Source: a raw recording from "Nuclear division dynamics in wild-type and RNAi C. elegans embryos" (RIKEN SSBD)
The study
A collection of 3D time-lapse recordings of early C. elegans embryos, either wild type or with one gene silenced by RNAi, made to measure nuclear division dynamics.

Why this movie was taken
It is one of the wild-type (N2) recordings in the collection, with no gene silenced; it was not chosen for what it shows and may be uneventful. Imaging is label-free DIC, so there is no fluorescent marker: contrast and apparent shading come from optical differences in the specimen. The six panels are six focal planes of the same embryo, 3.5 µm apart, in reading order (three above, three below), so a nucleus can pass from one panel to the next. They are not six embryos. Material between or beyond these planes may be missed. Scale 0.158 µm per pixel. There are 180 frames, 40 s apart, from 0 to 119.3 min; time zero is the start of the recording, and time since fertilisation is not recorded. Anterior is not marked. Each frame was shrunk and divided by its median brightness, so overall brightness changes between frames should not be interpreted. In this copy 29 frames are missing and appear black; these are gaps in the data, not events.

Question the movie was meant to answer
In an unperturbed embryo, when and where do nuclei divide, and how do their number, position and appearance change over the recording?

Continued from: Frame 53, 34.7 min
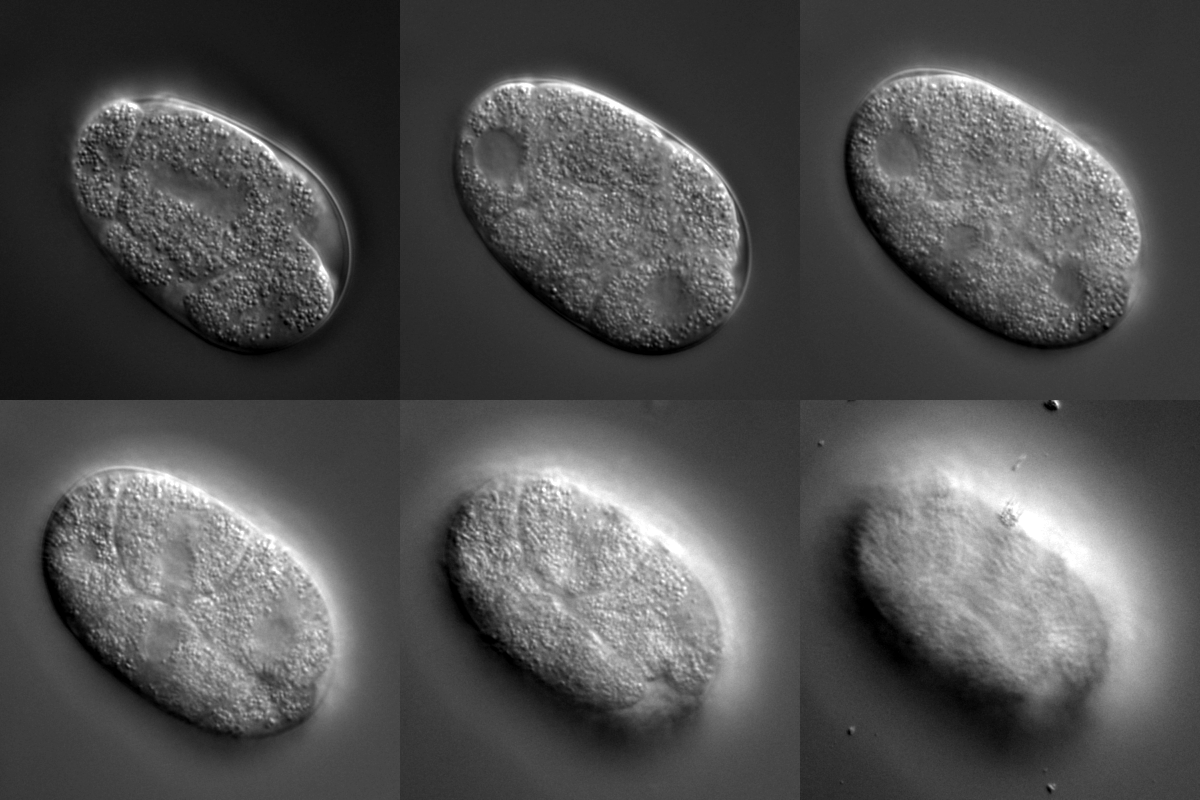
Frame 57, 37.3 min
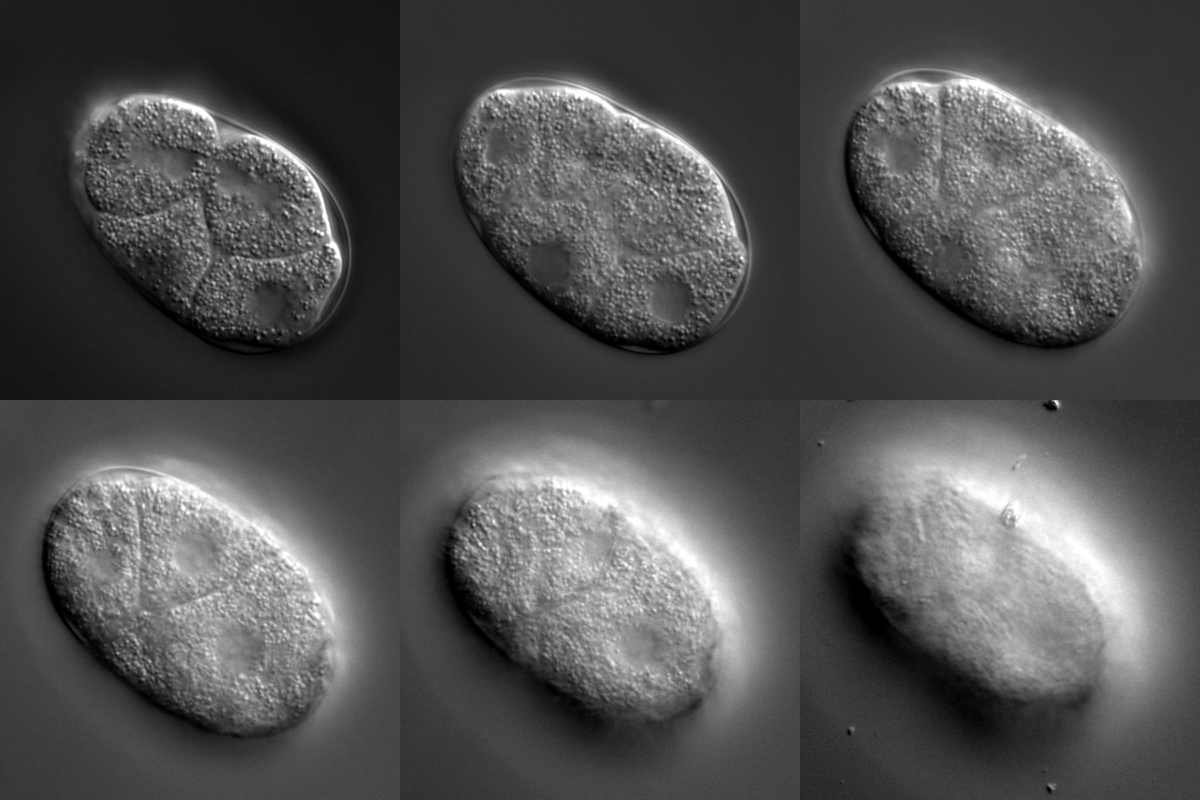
EMS has completed its anterior–posterior division, making a seven-cell embryo: four AB granddaughters, EMS's two daughters and P2. EMS's spindle region stays elongated through 35.3 min, a furrow indents its outer surface by 36.0 and deepens by 36.7, and by 37.3 min a boundary separates MS anteriorly from E next to P2. The smooth area in each is probably its re-forming nucleus. As the spindle lengthens, EMS also refills the gap it left near the eggshell. In other work, P2's signalling lowers nuclear POP-1 in E, committing it to gut; that is not visible here.

The roll continues: MS and E shift toward one flank, while a daughter of ABp enters the first plane on the other. Its nucleus rises from the third and fourth planes to the second and third, and has visibly enlarged, consistent with interphase nuclear import. A daughter of ABa, at the anterior pole, also rises with a round, sharp nucleus.

P2, the last of the four-cell-stage blastomeres left undivided, is now probably entering mitosis. Its nucleus, still round at 35.3 min, becomes an irregular granule-poor area through the second to fourth planes by 36.7–37.3, which fits envelope breakdown about three to four minutes after EMS's.

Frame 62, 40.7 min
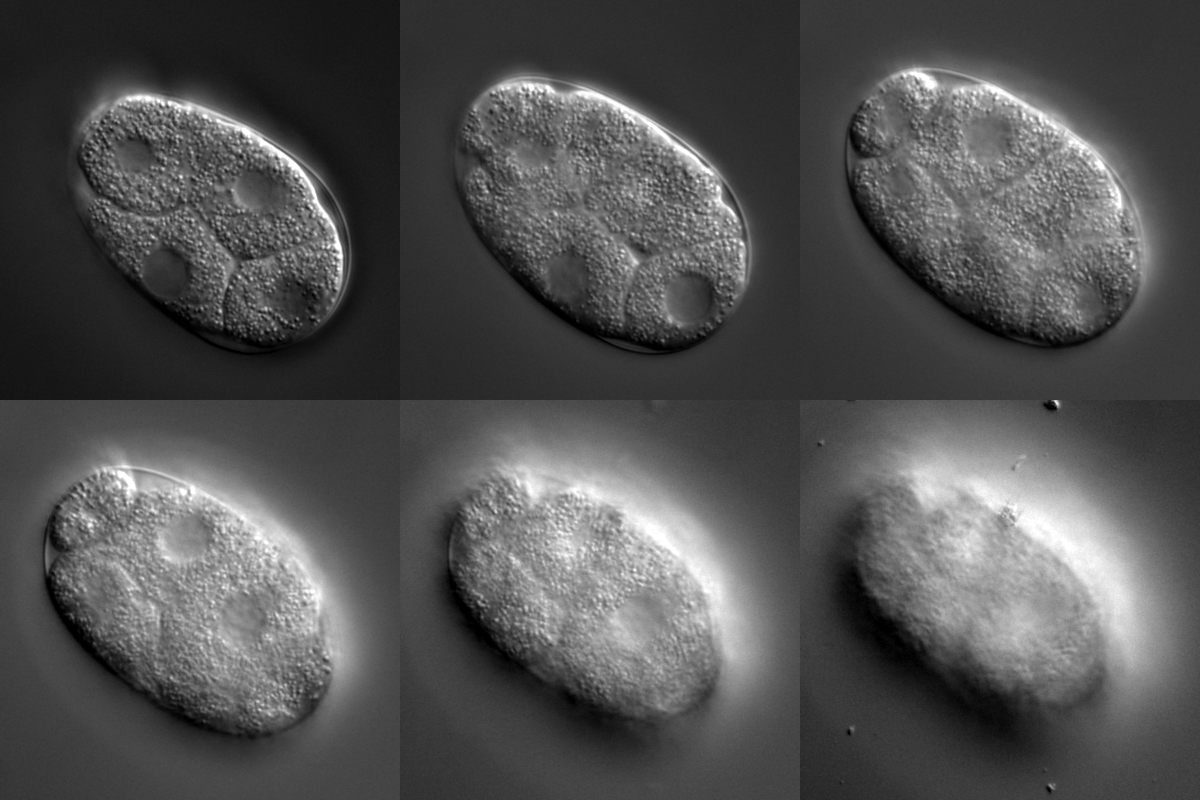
P2 divides, taking the embryo to eight cells. At the posterior pole its granule-poor region spans the second to fourth planes in two lobes by 38.0 min, probably in anaphase, a furrow pinches the cell at 38.7, and by 39.3 a boundary separates two rounded cells. The smaller, beside E, is probably P3, and the larger, beside ABp's daughters, is probably C. Their furrow follows EMS's by nearly three minutes, so the posterior lineage's lag persists. Gaps open under the eggshell around both cells, probably through mitotic rounding. Neither has a clearly outlined nucleus by 40.0 min.

MS and E have rebuilt their nuclei: the indistinct smooth areas at 37.3 min become round and outlined in the first plane from 38.7 min. Nuclear import probably drives their growth. E's nucleus then moves about 8 µm toward the posterior pole as its cell spreads over the flank of the newly divided P2 daughters, while MS's hardly shifts.

The AB granddaughters stay in interphase. The ABp daughter on the ventral-facing side keeps rising, its nucleus moving from the second plane into the first, while the anterior ABa daughter's nucleus sinks and becomes sharpest in the second. These opposite shifts suggest that cells or nuclei are now moving individually, beyond a shared roll.

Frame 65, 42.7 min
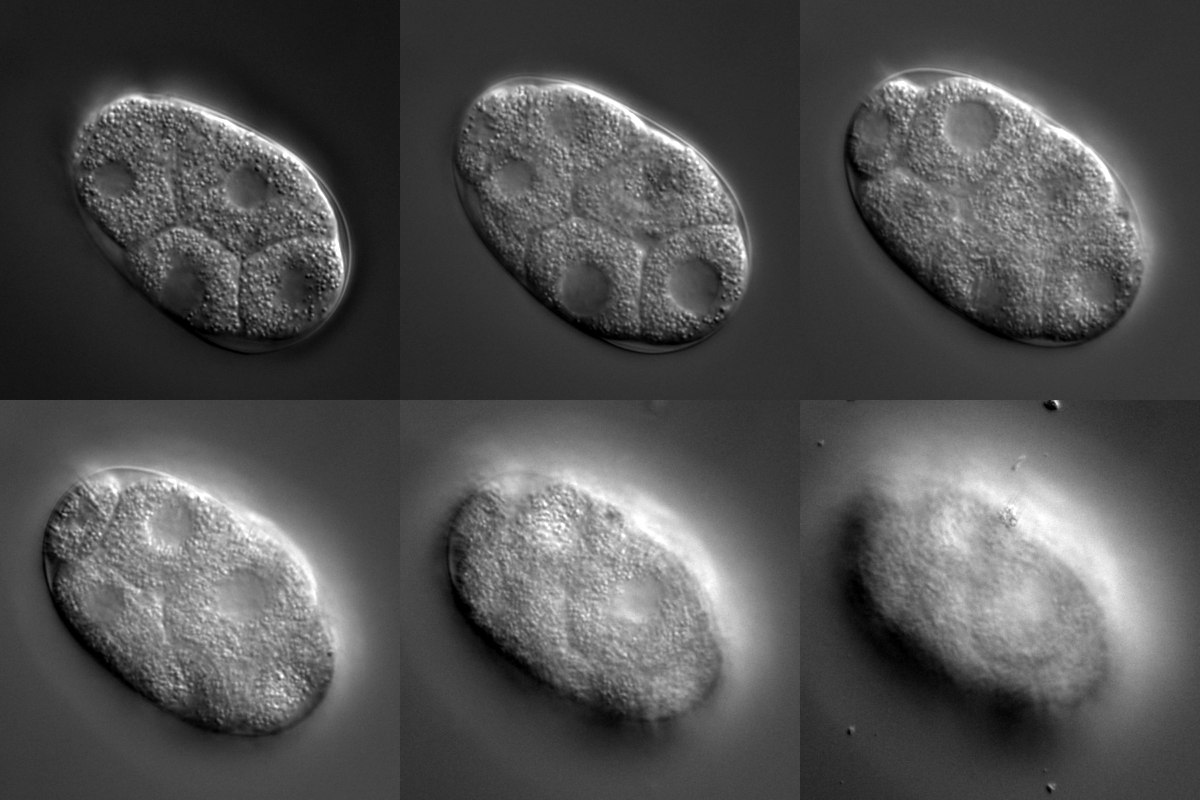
The eight-cell embryo is in interphase while its cells rearrange, and the main change is E spreading posteriorly as its AB neighbour rounds up. In the first plane, the ABp daughter next to E gives up much of its posterior flank between 41.3 and 42.0 min. Its boundary toward E and MS now bulges as a dome, and its nucleus shifts about 3 µm anteriorly, toward the ABa daughter, and becomes sharpest in the second plane, ending its earlier rise. E fills the vacated flank, its nucleus moving about 5 µm farther toward the posterior pole, and a distinct MS–E boundary appears. Local changes in actomyosin tension and adhesion probably drive this exchange of space.

At the posterior pole, P3 and C rebuild their nuclei: a small smooth nucleus is outlined in P3 in the third plane and another in C in the fourth by 42.7 min, both much smaller than the AB nuclei. This confirms that P2's mitosis is complete. The deeper daughter of ABp presses against P3, and its large nucleus becomes sharpest in the third plane, while gaps under the eggshell narrow.

No nucleus has visibly broken down, so all four AB granddaughters remain in step.

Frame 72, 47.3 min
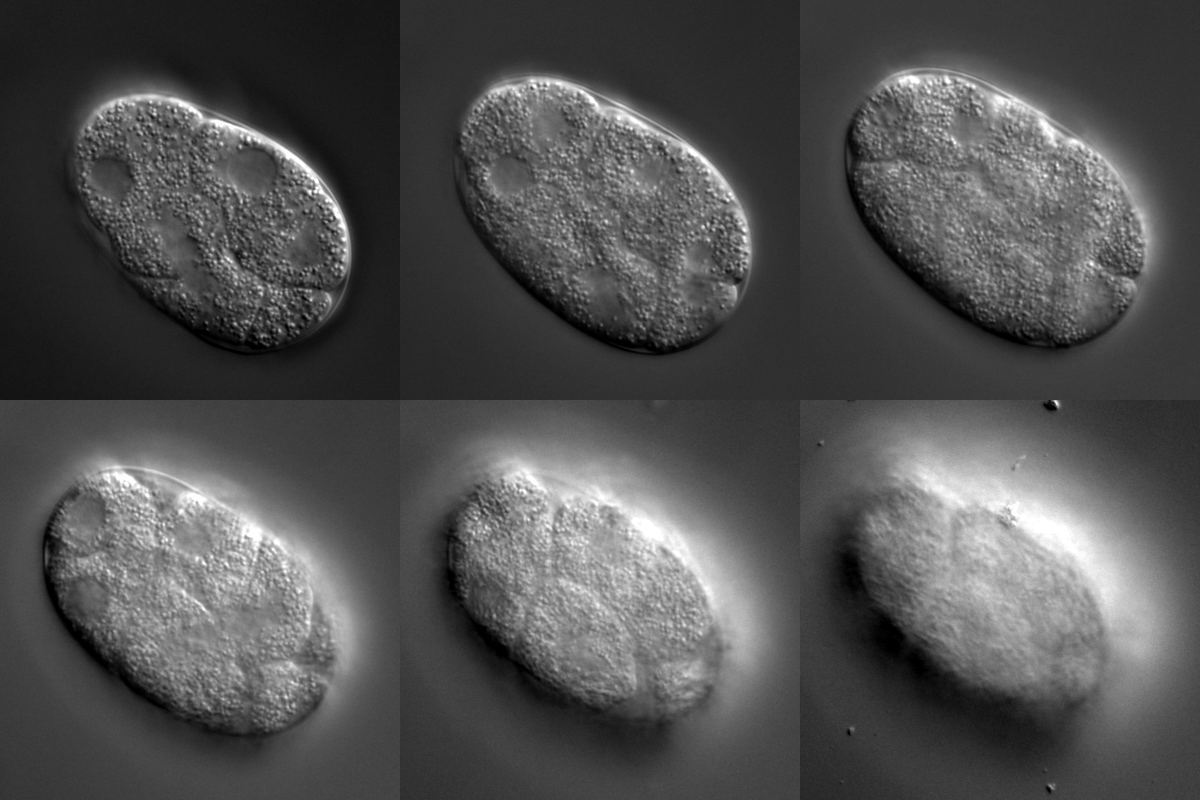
The AB granddaughters enter mitosis nearly together and most have cleaved by 47.3 min, taking the embryo towards twelve cells. Four large nuclei stay outlined at 43.3 min: the domed ABp daughter, its anterior ABa neighbour, and two deeper cells. The deeper nuclei begin to blur by 44.0, and all four are indistinct or irregular by 45.3. By 47.3 min new boundaries and small re-forming nuclei appear in several planes. The domed cell has a furrow with a smooth area on either side, so its separation may be incomplete. Shared inheritance of mitotic activators probably keeps these cells synchronous.

MS and E, in the first plane, and the smaller nuclei of C and P3 at the posterior pole remain intact. The descendants of P1 therefore now lag all four AB cells, extending the asynchrony first seen between AB and P1.

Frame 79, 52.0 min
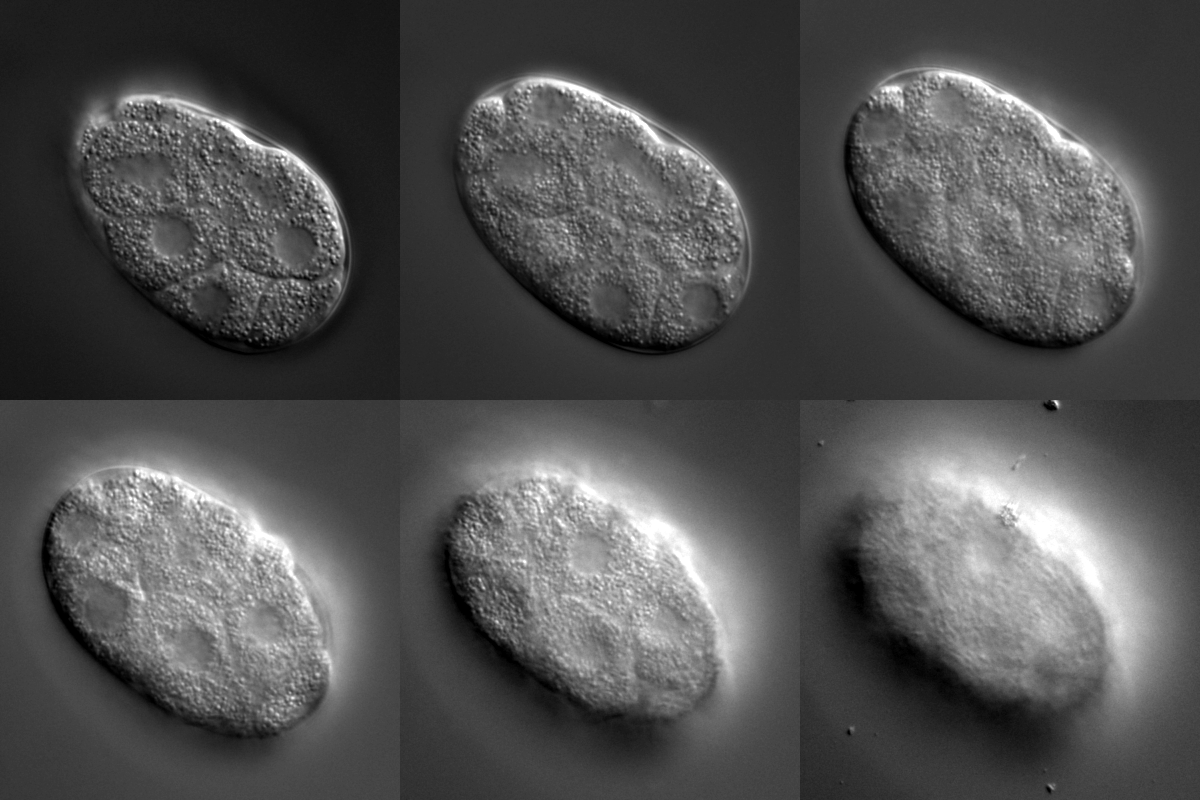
The embryo has reached twelve cells, and MS and E are now probably entering mitosis. All four AB granddaughters have finished dividing: eight rounded nuclei can be traced, five in the first three planes and three in the fourth and fifth. A boundary separates the domed cell's daughters by 48.0 min, settling that doubt, and their nuclei grow and become crisply outlined by 50.7 min, consistent with interphase nuclear import. Notches between the anterior daughters largely close, probably as post-mitotic rounding relaxes and adhesion returns.

MS and E keep round nuclei at 48.0 min, but these become broader and less distinct by 50.7 and irregular, elongated granule-poor areas by 52.0. This suggests envelope breakdown and early spindle formation, without furrows. Their near-synchrony makes their order unclear, though MS usually leads. The C and P3 nuclei, still outlined at the posterior pole, have enlarged, and C's is now the bigger, but neither has visibly broken down, preserving the lineage-specific lag.

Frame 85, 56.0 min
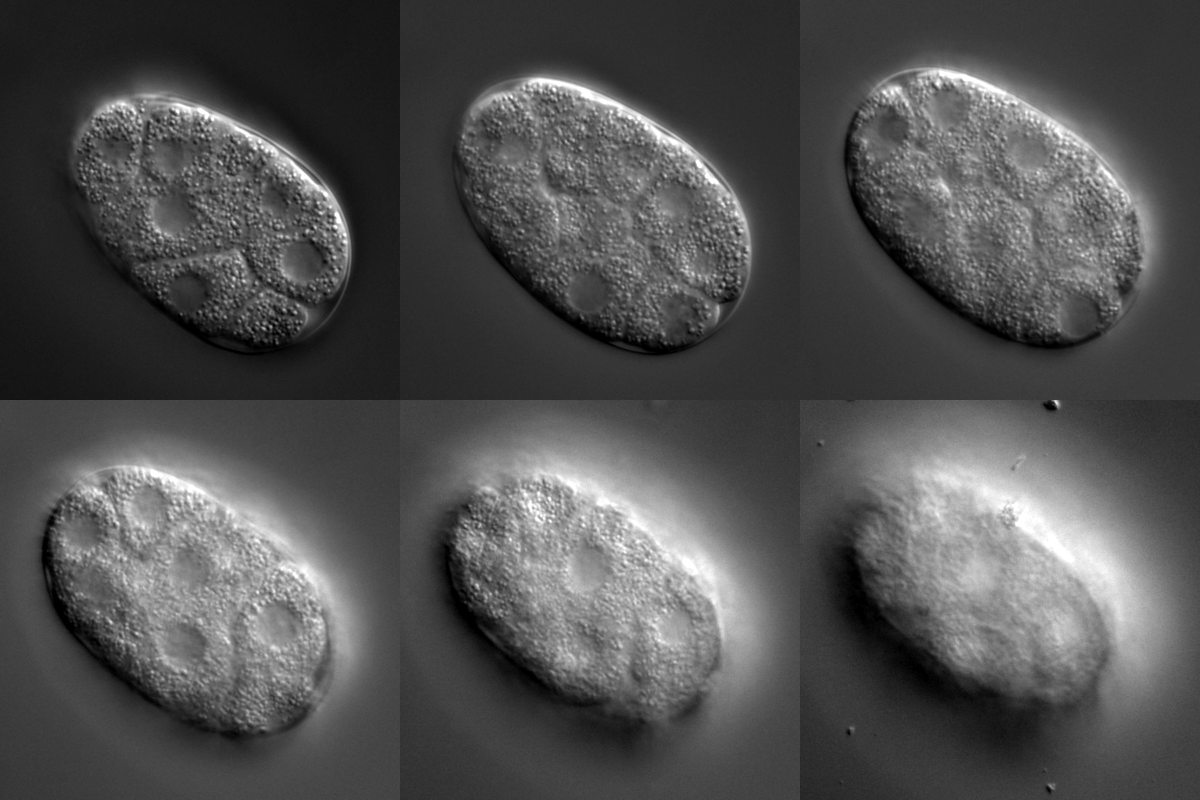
MS and E have probably both divided, taking the embryo from twelve to fourteen cells: eight AB-derived cells, two daughters each of MS and E, plus C and P3. A notch above the MS spindle region is deeper by 52.7 min, while E still shows an elongated granule-poor area without a clear furrow. By 54.0 min E has its own cleft. MS therefore probably leads, by about a minute or less.

By 56.0 min each pair has rebuilt round nuclei. E's daughters lie side by side in the first plane; those of MS are offset in depth, around the second and third. The surface notches close by then, probably as mitotic cortical tension falls and the daughters adhere.

C now enters mitosis, only a few minutes behind E. Its large nucleus, beneath E near the posterior pole, is sharp and round in the third plane at 54.0 min, but by 55.3–56.0 it has given way to a diffuse, elongated granule-poor area without a furrow. P3 keeps an intact nucleus, so the germline cell lags its sister. All eight AB nuclei remain outlined. The anterior AB cells round slightly and a gap opens between two of them, although their nuclei remain intact.

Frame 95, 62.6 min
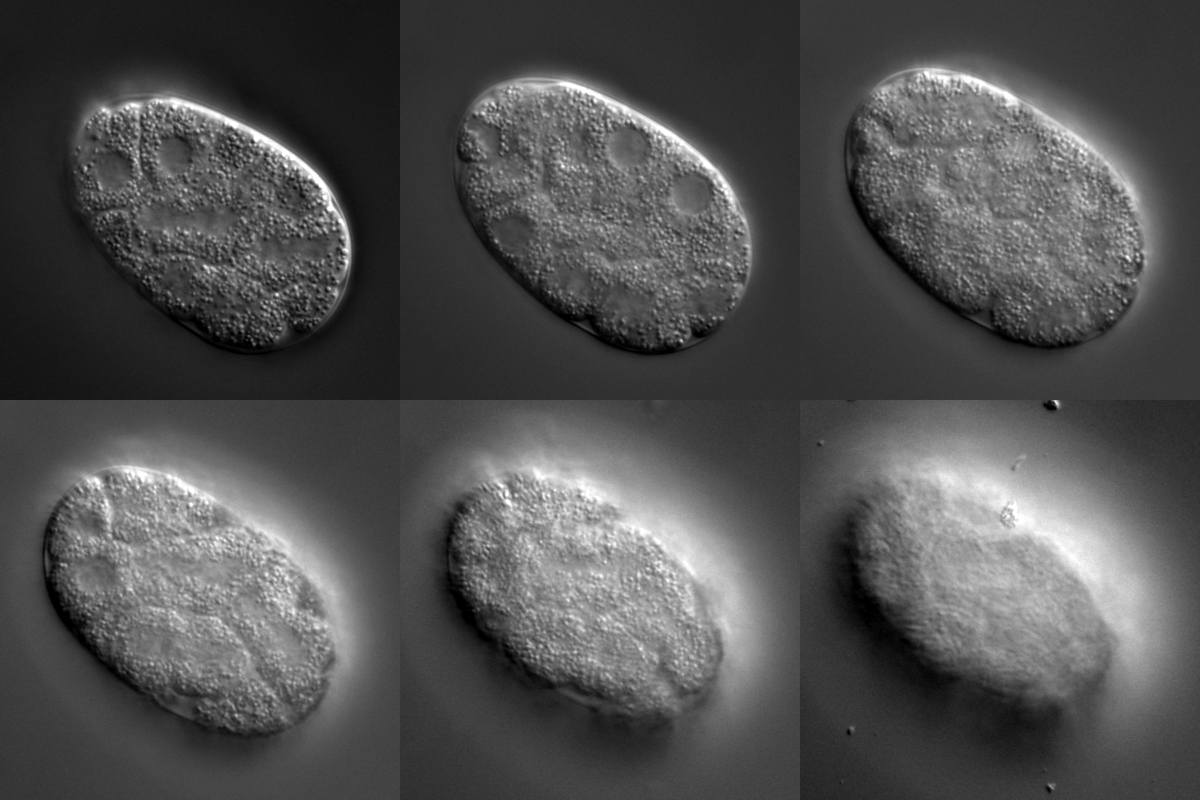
C has divided, making fifteen cells, and the eight AB-derived cells are now in mitosis together. C's region splits in depth: a boundary and surface notch appear by 57.3 min, and by 58.0 two smooth areas lie apart in the third and fourth planes. They stay compact while the AB cells break down, so C's daughters are in interphase at 62.6.

AB nuclei stay mostly round until 59.3 min, blur and broaden by 60.6–61.3, and by 62.6 are replaced by elongated granule-poor regions in the first, fourth and fifth planes. This fits envelope breakdown followed by spindle assembly and probably anaphase in the most elongated cells. Many of the regions run roughly along the embryo's long axis. Notches deepen between the anterior cells, but mitotic rounding could explain them and separation is not clear.

P3 probably divides alongside them. Its nucleus becomes irregular at 59.3–60.6 min, the cell rounds up with a gap beside it at 61.3, and by 62.6 granule-poor areas lie in both the second and fourth planes, as expected of a spindle lying in depth.

E's daughters keep round nuclei in the first plane, and MS's daughters both show large ones in the second. Lineage-specific cycle lengths, probably set by inherited regulators, keep them behind AB.

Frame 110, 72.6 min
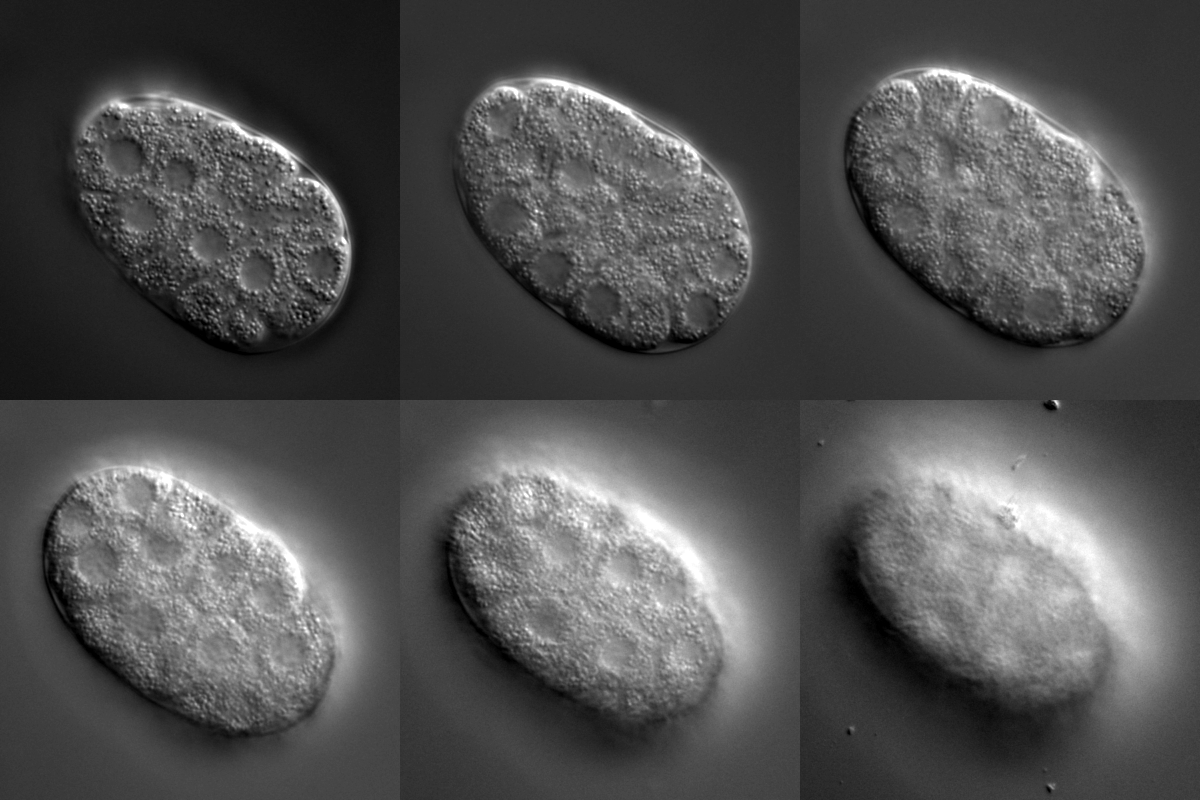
The AB lineage has completed another synchronous division, and the two MS daughters have now followed it into mitosis. Small, faint AB nuclei are re-forming by 64.0 min and become numerous, larger and sharper by 66.0–69.3 min. This fits eight AB cells becoming sixteen. P3 has divided too: at the posterior pole two small nuclei lie one above the other, in the second and fourth planes with none between, probably P4 beside E and D on the far side. With the large interphase nuclei of C's two daughters, this gives about twenty-four cells, although overlapping depths prevent a full count.

MS's daughters keep large, round nuclei through 69.3 min. The anterior one, now in the first plane, becomes irregular at 70.6 and disappears by 72.6; its posterior sister also loses its outline in the second plane. Envelope breakdown is likely. A notch and gap open along their surface, through mitotic rounding or early furrowing.

E's daughters remain in interphase. The anterior one's nucleus moves about 3–4 µm inward from the surface and becomes larger in the second plane. In other work, E's daughters start to internalise at the 26-cell stage, with contractile flows at their apices [PMC3583717]; this may be an early sign, though the cell itself has not visibly ingressed.

